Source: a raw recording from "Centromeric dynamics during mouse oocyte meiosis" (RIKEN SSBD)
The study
Confocal time-lapses of mouse oocytes in meiosis, on SUMO, PIAS ligases, Sgo2 and PP2A at centromeres, and on centromeric cohesion.

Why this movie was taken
It is one of a set filming tagged SUMO2 or SUMO3 in conjugatable (gg) or non-conjugatable (ga) form. Going by the folder name, this oocyte expresses SUMO2 ga, which should not attach to target proteins, so it probably serves as a control for the gg form. Green is the tagged SUMO; magenta is not named for this set and is probably H2B-mCherry (chromosomes). Single panel, a maximum projection of 10 planes 2.7 µm apart, so depth is lost and objects at different heights can overlap. 0.085 µm per pixel, field 30 µm, showing only part of the oocyte. 112 frames about 6.62 min apart, 0 to 734.4 min; no clock is printed. It is one of two recordings from the session, probably consecutive parts; the stage at the first frame is not recorded. Whole-field jumps are probably the microscope re-centring on the chromosomes. Smoothed, gamma 0.8, fixed contrast per channel for this movie alone; bleaching uncorrected. It was not chosen for what it shows and may be uneventful.

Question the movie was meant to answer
Where is non-conjugatable SUMO2 found relative to the chromosomes during oocyte meiosis, and does this change over time?

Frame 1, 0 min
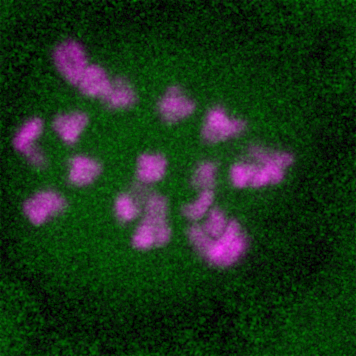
A mouse oocyte completes meiosis I by condensing its 20 pairs of homologous chromosomes into bivalents, breaking down the nuclear envelope, building a spindle without centrosomes and then separating the homologues. Cohesin holds each bivalent together. It is lost from the arms at anaphase I, while Sgo2 and PP2A protect it at the centromeres until meiosis II. SUMO2 is normally joined to target proteins through its C-terminal diglycine, with PIAS ligases promoting the transfer. The ga form should fail at that step, so this oocyte tests where SUMO2 goes without conjugation. Non-covalent binding to SUMO-interacting motifs could still concentrate it.

The oocyte is probably in prometaphase I, after nuclear envelope breakdown: the chromosomes (probably H2B-mCherry) are compact, separate, blocky bodies scattered over roughly 20 µm, with no plate yet. Some overlap in projection, so the full 20 cannot be counted. SUMO2 ga is diffuse, with no foci or caps on the bivalents where centromeres might lie. It is somewhat stronger among and around the chromosomes than in the dim zone surrounding them, and rises again farther out. Soluble protein may fill the forming spindle region, from which large organelles are generally excluded, while organelles crowd it out of the surrounding zone. The spindle itself is unlabelled, so that remains a guess.

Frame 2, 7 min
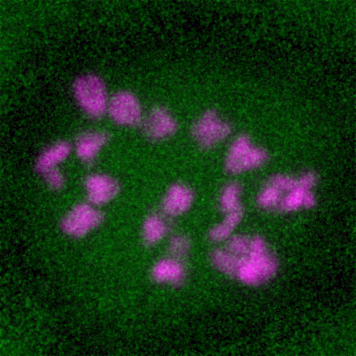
The bivalents are moving individually by small amounts but are not gathering into a plate, which fits prometaphase I, when newly made microtubule contacts pull and push each bivalent separately. Nearly all of them shift together by about 3 µm, probably through re-centring or drift of the whole oocyte. Against that shared shift, the three bivalents that formed a touching chain separate slightly, while one outlying bivalent moves about 1.5 µm toward its neighbour. Weak or unbalanced kinetochore attachments, or microtubules pushing on the arms, could produce such uneven steps; in projection, part of the change may be rotation or movement in depth.

SUMO2 ga stays diffuse, with no enrichment on any bivalent or at a possible centromere. Its fuller zone and the dim surround shift with the chromosomes, so they belong to the cytoplasm around them rather than to uneven illumination. That is compatible with a forming spindle region, but does not prove one.

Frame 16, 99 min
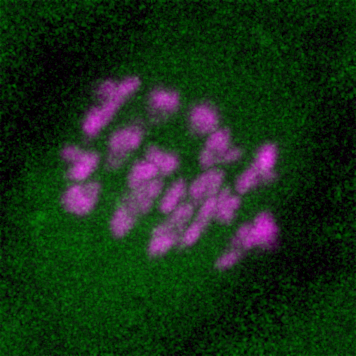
The bivalents are becoming bioriented: each pair of homologues turns and stretches along a roughly shared direction, probably because their kinetochores are being pulled toward opposite poles while chiasmata, held by arm cohesin, resist. They first shuffle out of their clumps, then line up as elongated bodies from about 53 to 66 min. Several are strikingly stretched by 86 min, and by 99 min many have drawn closer into a broad, staggered band across that direction. This is late prometaphase I, not yet a tight plate, and no homologues have clearly separated.

SUMO2 ga forms no caps or centromere-like foci on the stretched bivalents. Its fuller zone now takes the shape of a broad barrel along the stretch direction, roughly 20 µm wide, with dimmer cytoplasm flanking it. This strengthens the earlier guess that soluble SUMO2 fills the spindle: in other mouse oocytes, vesicles and then mitochondria form layers around the meiosis I spindle (PMC6959240). Faint patches also appear near the barrel's ends, on one side at 86 to 93 min, about 14 µm from the band's centre, and on the other by 99 min. They are weak in any one frame, but their place fits microtubule-organizing material at the spindle poles.

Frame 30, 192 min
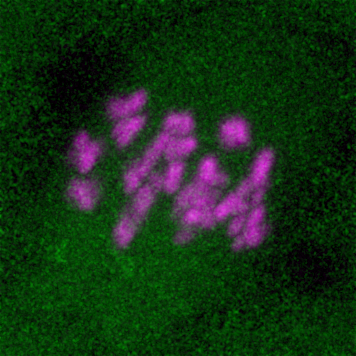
The oocyte stays in late prometaphase I: the bivalents are held under tension but have not settled into a tight plate. Most keep stretching along the same direction, and several appear drawn out into long, thin bodies at different times, though overlap in projection can mimic one long bivalent. They keep shifting and regrouping within a band that hardly narrows, about 17 to 19 µm long. A compact bivalent stays near one face throughout, and two at one end are tilted off the common direction at 192 min. No homologues clearly separate, so arm cohesin is probably still holding. In other mouse oocytes, stable kinetochore attachments take hours to mature while Aurora kinases correct errors, which would suit this slow, restless alignment.

SUMO2 ga forms no centromere-like foci and still fills the barrel on both sides of the band, more strongly on one. On that fuller side a faint patch recurs in most frames of this interval, roughly 11 µm from the band's centre; a weaker one recurs opposite, about 14 µm out, at some times. Their persistence at both ends of the stretch axis makes microtubule-organizing material at the poles the likeliest reading, with SUMO2 ga held there by non-covalent binding or trapping.

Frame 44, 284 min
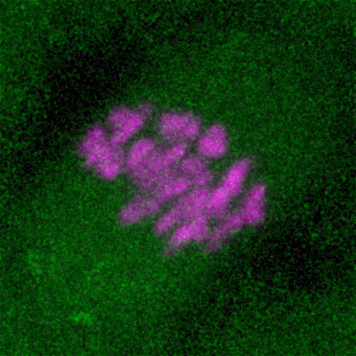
The bivalents are congressing: opposing kinetochore pulls, probably helped by pushes on the arms, are drawing stragglers into a more compact plate. Most of this happens after about 238 min. The compact bivalent that stood off one face moves in and nearly joins the band by 271 to 284 min, and the separate bodies at one end close up with their neighbours. Stretched bivalents still lie along the common axis, but the very long bodies seen up to 238 min give way to shorter ones; overlap in projection may have exaggerated them. The band, still staggered and about 16 µm long, shows no homologue separation, so this is approaching metaphase I.

SUMO2 ga still forms no centromere-like foci. The patches on the fuller side grow clearer: two or more recur there, roughly 13 to 15 µm from the band's centre and spread along an arc that closes the end of the SUMO2-filled barrel. That is how microtubule-organizing centres would lie across a broad, acentrosomal pole, where unconjugated SUMO2 might bind non-covalently. At the opposite end only occasional weak specks stand at a similar distance, no longer clear of the noise, perhaps because that pole lies out of focus.

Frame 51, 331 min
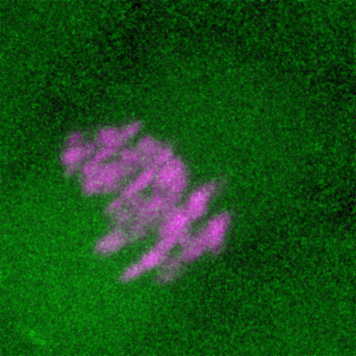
The oocyte brings in its last obvious straggler and moves closer to metaphase I. The compact bivalent off one face touches its neighbours at 298 min, stands apart again at 304 min, then joins the band by 318 min and stays there. That hesitation suggests opposing pulls on its kinetochores only recently came into balance. The band is now about 15 µm long and smoother along that face, but the other end is still staggered. The thin, roughly 11 µm body there is probably bivalents lined up in projection, since it has several bright knots and no homologues clearly part.

SUMO2 ga brightens over the whole field, by about 1.6-fold from 284 to 331 min and most steeply in the dim flanks, after staying nearly level earlier. Continued synthesis of the tagged protein could do this, as could a change in the spindle's depth. The signal still avoids centromere-like foci. Its polar patches keep about 14 µm from the band's centre as the whole assembly shifts, and at 284 and 304 min two lie roughly 6 µm apart. This strengthens the case for microtubule-organizing material at a broad pole; by 331 min the second may simply be out of view.

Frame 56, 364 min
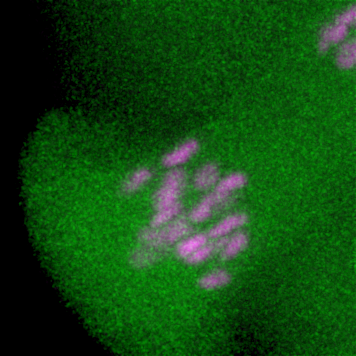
The oocyte enters anaphase I, and its homologues part after hours under tension. In other mouse oocytes, APC/C activation frees separase to cleave arm cohesin and release the chiasmata, while Sgo2 and PP2A protect centromeric cohesin; that is probably what underlies this step. The band holds, still staggered, through 351 min. By 357 min two sets of shorter bodies stand roughly 8 µm apart, and by 364 min about 20 µm, with most of the inner set out of view. Faint bodies between the sets at 357 min could be late-separating homologues or overlap.

The outer set lies beneath a rounded bulge of cortex with a notch on one side, probably the first polar body forming; no complete furrow is visible.

SUMO2 ga fills the bulge and the cytoplasm between the sets, without centromere-like foci or a midzone band. Its polar patch persists near the cortex until 351 min, then is no longer detectable, perhaps because pole material disperses or leaves the imaged depth.

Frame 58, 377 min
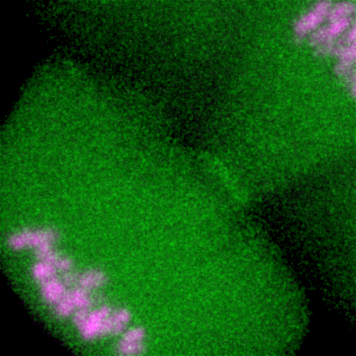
The oocyte carries through late anaphase I and starts pinching off its first polar body. The two homologue sets move from roughly 20 µm apart to about 27 µm at 371 min and 30 µm or so at 377 min, approximate because the inner set is partly out of view. Such distances imply spindle elongation (anaphase B), since shortening of kinetochore fibres alone could not carry the sets so far. The outer set also closes on the cortex, from about 12 to 4 µm. Its chromosomes are still separate rods along the axis at 371 min, then pack into a curved row by 377 min.

Between the sets, clefts deepen from both sides until only a neck about 5 µm wide seems to remain, probably through actomyosin constriction.

SUMO2 ga stays diffuse in both future cells, without centromere-like foci, but a faint line now crosses the neck. It is about 1 µm thick and roughly half again as bright as the neck on either side, though little brighter than the bulk cytoplasm. It probably marks the spindle midzone, through non-covalent binding or trapping among bundled microtubules; overlapping edges would not add up to a brighter line in a maximum projection, but a locally thicker disc of cytoplasm could still resemble one.

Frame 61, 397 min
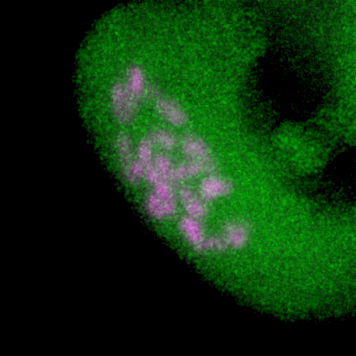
The first polar body is close to being pinched off. The clefts on both sides open into clear gaps, but the neck stays about 4 to 5 µm wide, so closure has slowed and abscission is not visible. The outer chromosomes flatten into a tight curved row under the cortex at 384 min, as expected at telophase. The row then opens from about 3 to 7 µm wide, with separate bodies by 397 min; the inner set leaves view.

SUMO2 ga keeps its line across the neck through 390 min, then forms an oval about 4 to 5 µm long. That persistence, with the line about half again as bright as the rest of the neck, favours real midzone or midbody material. Line and row broaden together, so the division axis is probably tilting and showing both discs more face-on; the plate may also loosen as its microtubules disassemble. The chromosomes look fainter, through less overlap, depth or some decondensation.

SUMO2 ga does not concentrate on the chromosomes, giving no sign of nuclear re-formation.

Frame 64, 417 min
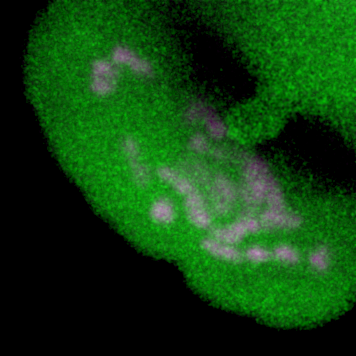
The outer chromosomes are losing their telophase order and scattering inside the polar body. Their span grows from about 17 to 24 µm, most of it by 410 min, and several pull back from the cortex while others approach the neck. Tilt alone, which I favoured earlier, cannot explain this much spreading. The polar body's half of the spindle has probably disassembled, leaving chromosomes to drift or be carried by cytoplasm and a changing cortex. They remain separate rods, blobs and a curved strand about 6 µm long, so clear decondensation into a nucleus is not visible; their dimming could be depth or bleaching.

The neck persists, about 3.5 to 4 µm wide, with no abscission visible. SUMO2 ga's oval there becomes a blunt tongue joined to the oocyte side, perhaps the midbody region seen from another angle. A notch also appears in the polar body's outer cortex by 417 min, possibly from local actomyosin contraction.

SUMO2 ga stays diffuse, without chromosome or centromere enrichment.

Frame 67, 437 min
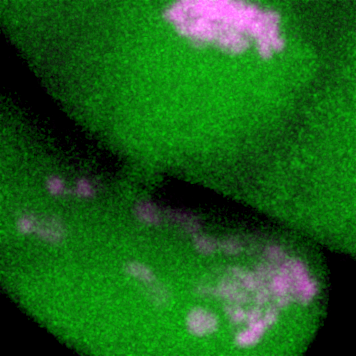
The oocyte's retained chromosomes come back into view, as re-centring brings them in from 430 min, and have probably entered meiosis II without re-forming a nucleus. They form a dense, knobbly band about 10 µm long, partly out of view, far tighter than the scattered polar body set. SUMO2 ga fills the cytoplasm between this band and the cortex more strongly than the flanking zones, as it did around the meiosis I chromosomes. A new spindle excluding organelles would explain both, though none is labelled.

The polar body's chromosomes remain dispersed over about 25 µm, but those at one end gather into a clump, probably carried by cytoplasm or the changing cortex. Their dimness beside the retained set may reflect looser packing, depth or partial decondensation.

The neck fades by 437 min, through further narrowing or leaving the imaged depth; abscission is not established. The polar body's notch smooths out by 423 min, suggesting a transient contraction. SUMO2 ga still shows no distinct centromere-like foci.

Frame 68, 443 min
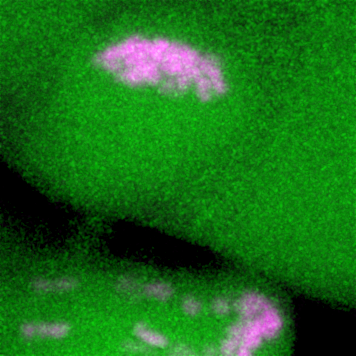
The oocyte keeps its retained chromosomes together as a compact meiosis II group, with no sign that a nucleus is re-forming. Another whole-field shift brings nearly all of them into view: a knobbly band about 11 µm long and 4 µm thick, roughly parallel to the cortex facing the polar body. A new spindle is probably gathering them, although the loose tail at one end means metaphase II alignment is not established. SUMO2 ga still fills the cytoplasm on the cortical side more strongly than the flanks, without enrichment on chromosomes or at possible centromeres.

The polar body's chromosomes remain scattered, but some now appear as distinct rods and the end clump looks denser and brighter, though partly out of view. This weakens my suggestion of decondensation and favours depth or orientation as the cause of their earlier dimness.

A faint bridge of SUMO2 ga still seems to span the gap between the cells, so the neck probably persists; projection leaves abscission unresolved.

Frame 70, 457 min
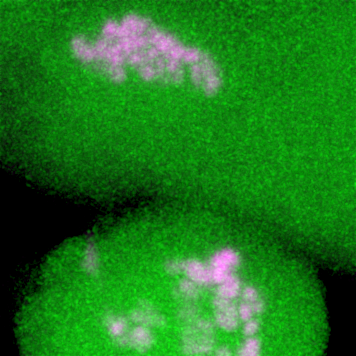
The oocyte's retained chromosomes loosen from a dense group into visibly separate bodies, probably as a young meiosis II spindle begins catching and moving them individually. The band lengthens from about 11 to 13 µm and thickens from roughly 4 to nearly 6 µm, with knobs projecting from both faces by 457 min. Tilt in projection could contribute. This fits prometaphase II better than an aligned plate, and the chromosomes stay condensed, with no nucleus forming.

The polar body shifts about 4 µm relative to the retained set and its near side fills most of the gap to the oocyte, touching or overlapping it in projection. The chromosome clump at its end opens into a branched chain of bodies and moves inward from the cortex. Rolling of the cell, cytoplasmic flow or both could do this.

SUMO2 ga still shows the faint bridge at 450 min, but contact or overlap hides it by 457 min, so abscission remains unresolved. Its fuller zone beside the band becomes less distinct, and no foci mark chromosomes or possible centromeres.

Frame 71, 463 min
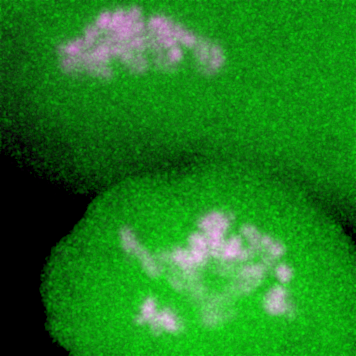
The oocyte keeps its retained chromosomes in prometaphase II: individual bodies continue to work loose without forming a plate. The group is now roughly 14 µm long, with shallow gaps opening along its length, as expected if microtubules of a young spindle are moving chromosomes separately, though a change of tilt could add to this.

The polar body shifts about 2 µm closer to this set, and the seam between the cells lengthens, so it is probably settling against the oocyte or rolling over it. Its chromosomes rearrange more than that shift explains. The bright branched clump loosens, a thin rod about 4 to 5 µm long moves inward from the cortex, and the bodies in view surround a chromosome-poor centre, roughly 15 µm across in all. With no sign of a common axis, passive transport by cytoplasm or cell rolling seems likelier than a working spindle.

SUMO2 ga stays diffuse in both cells, without centromere-like foci. The bridge remains hidden and abscission unresolved.

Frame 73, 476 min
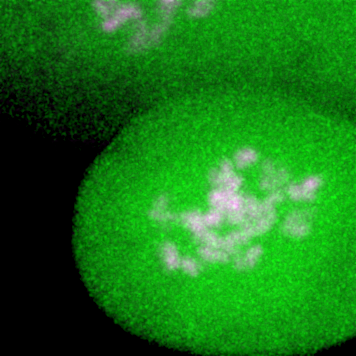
The oocyte's retained chromosomes loosen further in prometaphase II. By 470 min the set is about 15 µm long and has thickened from roughly 6 to 9 µm, with separate rods and a lengthwise gap between two uneven rows. A young spindle may be spreading them outward, but a tilting band seen more face-on would open in the same way. Most of the set is out of view by 476 min, so alignment cannot be followed.

The polar body rounds up, its angular shoulder smoothing into an even curve, probably as cortical tension evens out or the cell rolls. Its chromosomes rearrange while their overall span stays near 15 µm. A chain of short bodies facing the oocyte at 470 min largely breaks up by 476 min, and more material occupies the centre. That reshuffling, with no shared axis, still favours passive carriage or rolling over a working spindle. They remain condensed, with no nucleus.

SUMO2 ga stays diffuse, without chromosome-associated foci; overlap at the seam leaves abscission unresolved.

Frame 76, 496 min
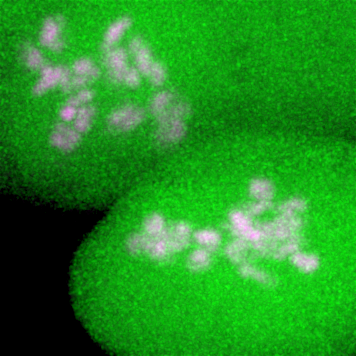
The oocyte's retained chromosomes are still in prometaphase II and now spread into about a dozen or more distinct rods and blobs. Most of the set is visible again by 483 min. Its short dimension widens from roughly 8 to 11.5 µm by 496 min while its length stays near 14 to 15 µm, leaving a loose arrangement with gaps inside. A young spindle may be distributing chromosomes around its surface, as prometaphase spindles do in other mouse oocytes, but a band turning face-on would also widen; no plate edge settles the matter.

The polar body's chromosomes change from one central mass into two uneven groups, linked only by a few bodies at 483 to 490 min. Its tip narrows with a notch at 490 min and is smooth again by 496 min. Brief cortical contraction could be stirring the contents, and the lack of two matching, directed sets argues against anaphase.

SUMO2 ga forms no foci or coat on these well-separated chromosomes. A fuller patch of it does reappear in the oocyte by 490 min, at first on the side of the set away from the cortex, and reaches over the chromosomes by 496 min. It resembles the zone that lay beside the set near 440 min, so it is probably the organelle-poor spindle region coming back into the imaged depth. Abscission stays unresolved.

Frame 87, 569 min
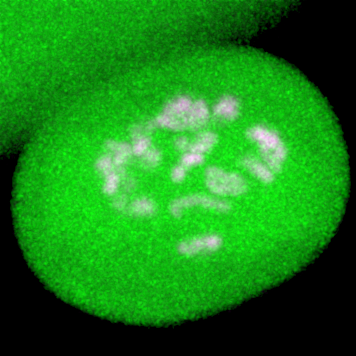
The polar body's chromosomes loosen into an open, ring-like arrangement and then move more slowly. The two groups rearrange through 509 to 529 min. By 556 min separate rods, blobs and curved strands surround several central bodies, and most are recognisable in similar relative places at 569 min, spread over about 16 by 13 µm. The slowing is only partial, and could reflect quieter cytoplasm or a weak microtubule array holding chromosomes around a centre, so I now favour passive transport less firmly. They remain condensed, without a nucleus or a plate. The cell is a smooth oval about 29 by 23 µm, and no new cortical notch appears.

The oocyte's retained chromosomes stay separate and unaligned through 529 min, consistent with prometaphase II, although a plate seen face-on would also look scattered. One body lies apart toward the polar body from about 503 min. Most are out of view by 543 min.

SUMO2 ga now fills a rounded zone about 15 µm across that surrounds the retained set by 516 min, about 1.3 times as bright as the oocyte cytoplasm beyond it. This is probably the meiosis II spindle region, freed of organelles, with the chromosomes spread over or across it. No foci mark chromosomes or possible centromeres in either cell. No bridge is seen around the outlined polar body, but one could hide in the seam, so abscission remains unproven.

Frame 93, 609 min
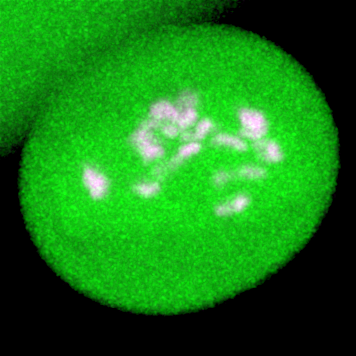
The polar body's chromosomes keep rearranging slowly without organising for another division. Their spread stays near 16 to 17 µm along the cell's long axis but shrinks from about 13.5 to 10.5 µm across it, as bodies on the oocyte side and the opposite side move inward from the cortex. One compact body works free of its neighbours by 582 min and stays isolated, while central bodies merge into a loose cluster facing the oocyte and the ring breaks up. Weak microtubule pulling or cytoplasmic flow could do this, and slow rolling would also change the projected outline, so passive transport remains unproven. The chromosomes stay condensed, with neither plate, directed separation nor nucleus. By 609 min the cell itself becomes rounder, from about 30 by 22.5 to 28 by 24 µm without gaining projected area, so a change of cortical tension or a roll is likelier than swelling.

SUMO2 ga fills a band roughly 10 µm wide along the cell's long axis, about 1.3 times as bright as the cytoplasm nearer the cortex. The chromosomes lie in it and along its oocyte side. Organelles kept to the periphery could shape it, perhaps around leftover spindle material, though the cell's greater thickness there could contribute. SUMO2 ga forms no chromosome or centromere-like foci. The oocyte's retained set stays out of view, and the seam still hides whether abscission is complete.

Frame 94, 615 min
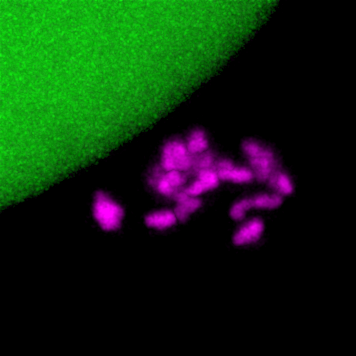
The first polar body abruptly loses its soluble contents, most likely because its plasma membrane has ruptured. SUMO2 ga disappears from the entire cell within one 6.6 min interval, yet its chromosomes remain in view and the neighbouring oocyte stays bright, so neither bleaching nor loss of focus explains it. In other mouse oocytes the first polar body commonly degenerates; osmotic stress, a death pathway or light damage could have triggered it here.

The chromosomes keep nearly the same arrangement, about 17 µm across, after a shared shift. Remaining gel-like cytoplasm or a cell ghost probably holds them, and histone H2B stays with the DNA. No SUMO2 ga remains visible on them, supporting a freely soluble pool without stable chromatin binding, although rupture could also wash off weakly bound protein.

The oocyte's retained SUMO2 ga implies that the neck had closed or been sealed by now. Its outline advances slightly toward the polar body remains, perhaps because pressure from that turgid neighbour has gone.

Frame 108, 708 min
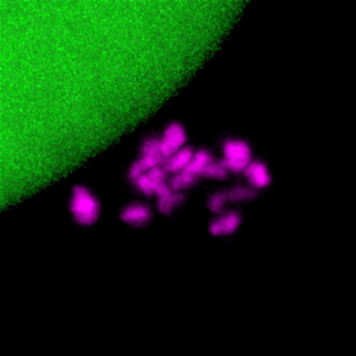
The ruptured polar body has become an inert remnant, probably because losing its soluble contents, and with them ATP, ended the transport that had moved its chromosomes. After slight changes by 629 min, the same rods, curved strand and isolated body keep their relative places through 708 min, spanning about 17 µm as at rupture. Their brightness and sharpness come and go together, which fits small depth changes. Before rupture they rearranged within tens of minutes, so that motion probably needed living cytoplasm or an intact cell; this still does not separate microtubule pulling from flow or rolling. Insoluble cytoplasm probably now anchors them, and they show no obvious dispersal, swelling or loss of H2B signal.

SUMO2 ga never returns to the remnant or appears on its chromosomes. In the oocyte it stays bright and diffuse, so that cell's membrane is intact. The oocyte's border shows no clear further advance, giving little support to my pressure-release idea. Its retained chromosomes are out of view, so meiosis II progress cannot be judged.

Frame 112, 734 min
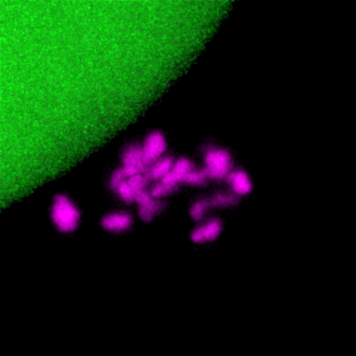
The ruptured polar body stays inert to the end of the recording, and the oocyte beside it stays intact. The chromosomes keep their arrangement and roughly 17 µm span. They shift together with the oocyte's border by about 2 µm or less at a time, so the remnant still moves with its neighbour and is probably held against it, perhaps by the zona pellucida. The curved strand and some neighbours sharpen at 721 min while others dim, then this reverses, as a brief depth change would cause. Two hours after rupture the chromosomes remain condensed, with no obvious dispersal.

SUMO2 ga is still bright and diffuse in the oocyte and absent from the remnant. Across the movie it formed no centromere-like foci; its departures from an even spread were the fuller spindle-like zones, the probable pole patches and the midzone line. In another oocyte of this set, conjugatable SUMO3 does form bright foci on the chromosomes late in meiosis I. That contrast fits centromeric SUMO enrichment requiring conjugation, although SUMO2 gg at the same stage is the exact comparison. The retained chromosomes remain out of view, so the outcome of meiosis II is unknown.

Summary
A mouse oocyte segregates homologues by pulling paired kinetochores toward opposite poles while arm cohesin resists. At 0 min the bivalents are scattered, probably in prometaphase I. They stretch along a common axis from about 53 to 99 min, then spend hours forming a band that is still staggered at 331 min.

Homologues part between 351 and 357 min, probably after APC/C and separase activation. The sets lie about 30 µm apart by 377 min as the first polar body pinches off. The retained chromosomes stay condensed and are compact at 437 to 443 min, then spread into separate bodies by 496 min. This fits prometaphase II, but they leave view before any outcome.

The polar body's chromosomes scatter and rearrange. At 615 min that cell loses its soluble SUMO2 ga within one interval, probably through membrane rupture. Its chromosomes then nearly stop rearranging through 734 min, while the oocyte remains intact.

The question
The movie answers this partly. SUMO2 ga is mainly diffuse, with no chromosome coat, caps or centromere-like foci at any stage: its level over the chromosomes stays within about 12% of that beside them. Its broad distribution does change. In meiosis I it fills a barrel about 20 µm wide around the bivalents, probably the spindle; it lies beside the retained chromosomes near 440 min and fills a rounded zone about 15 µm across around them by 516 min. Patches mark the probable poles, at both ends between about 86 and 192 min and clearly at one end until 351 min. A line crosses the division neck at 377 to 390 min. After 615 min none is detectable on the polar body's chromosomes.

Another oocyte of the set, expressing conjugatable SUMO3, shows bright foci on its chromosomes late in meiosis I, as expected if centromeric SUMO needs conjugation; SUMO-2/3 is known to concentrate at centromeres (PMC4616058). Projection and a bright soluble pool could hide weak binding here, and centromeres and spindle are unlabelled.

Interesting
1. SUMO2 ga gathers at probable spindle poles (clearest from 271 to 331 min) and in the midzone without conjugation, through SUMO-interacting motifs or trapping. I am fairly sure the pole patches are real, since a second SUMO2 ga oocyte shows similar ones, and less sure of the midzone line and of what either contains. Tests: co-image tubulin, pericentrin and a midzone marker; mutate SUMO2's motif-binding surface; express the tag alone.

2. The polar body's chromosomes rearrange until rupture, then hold their pattern for two hours. Living cytoplasm or residual microtubules may move them. The arrest is clear, though motion had already slowed and the cause is unknown. Tests: label microtubules and actin; apply nocodazole or an actin inhibitor before rupture; ablate the membrane deliberately.

3. SUMO2 ga looks roughly three times brighter in the oocyte by 734 min than at 0 min, despite uncorrected bleaching, with the rise starting near 284 min. A second SUMO2 ga oocyte also brightens late. Continued translation of injected mRNA, if that was the method, could explain this, as could changed depth or position. I am fairly sure of the brightening, unsure of its cause. Tests: measure whole-oocyte intensity against an inert co-expressed reporter, with and without cycloheximide.

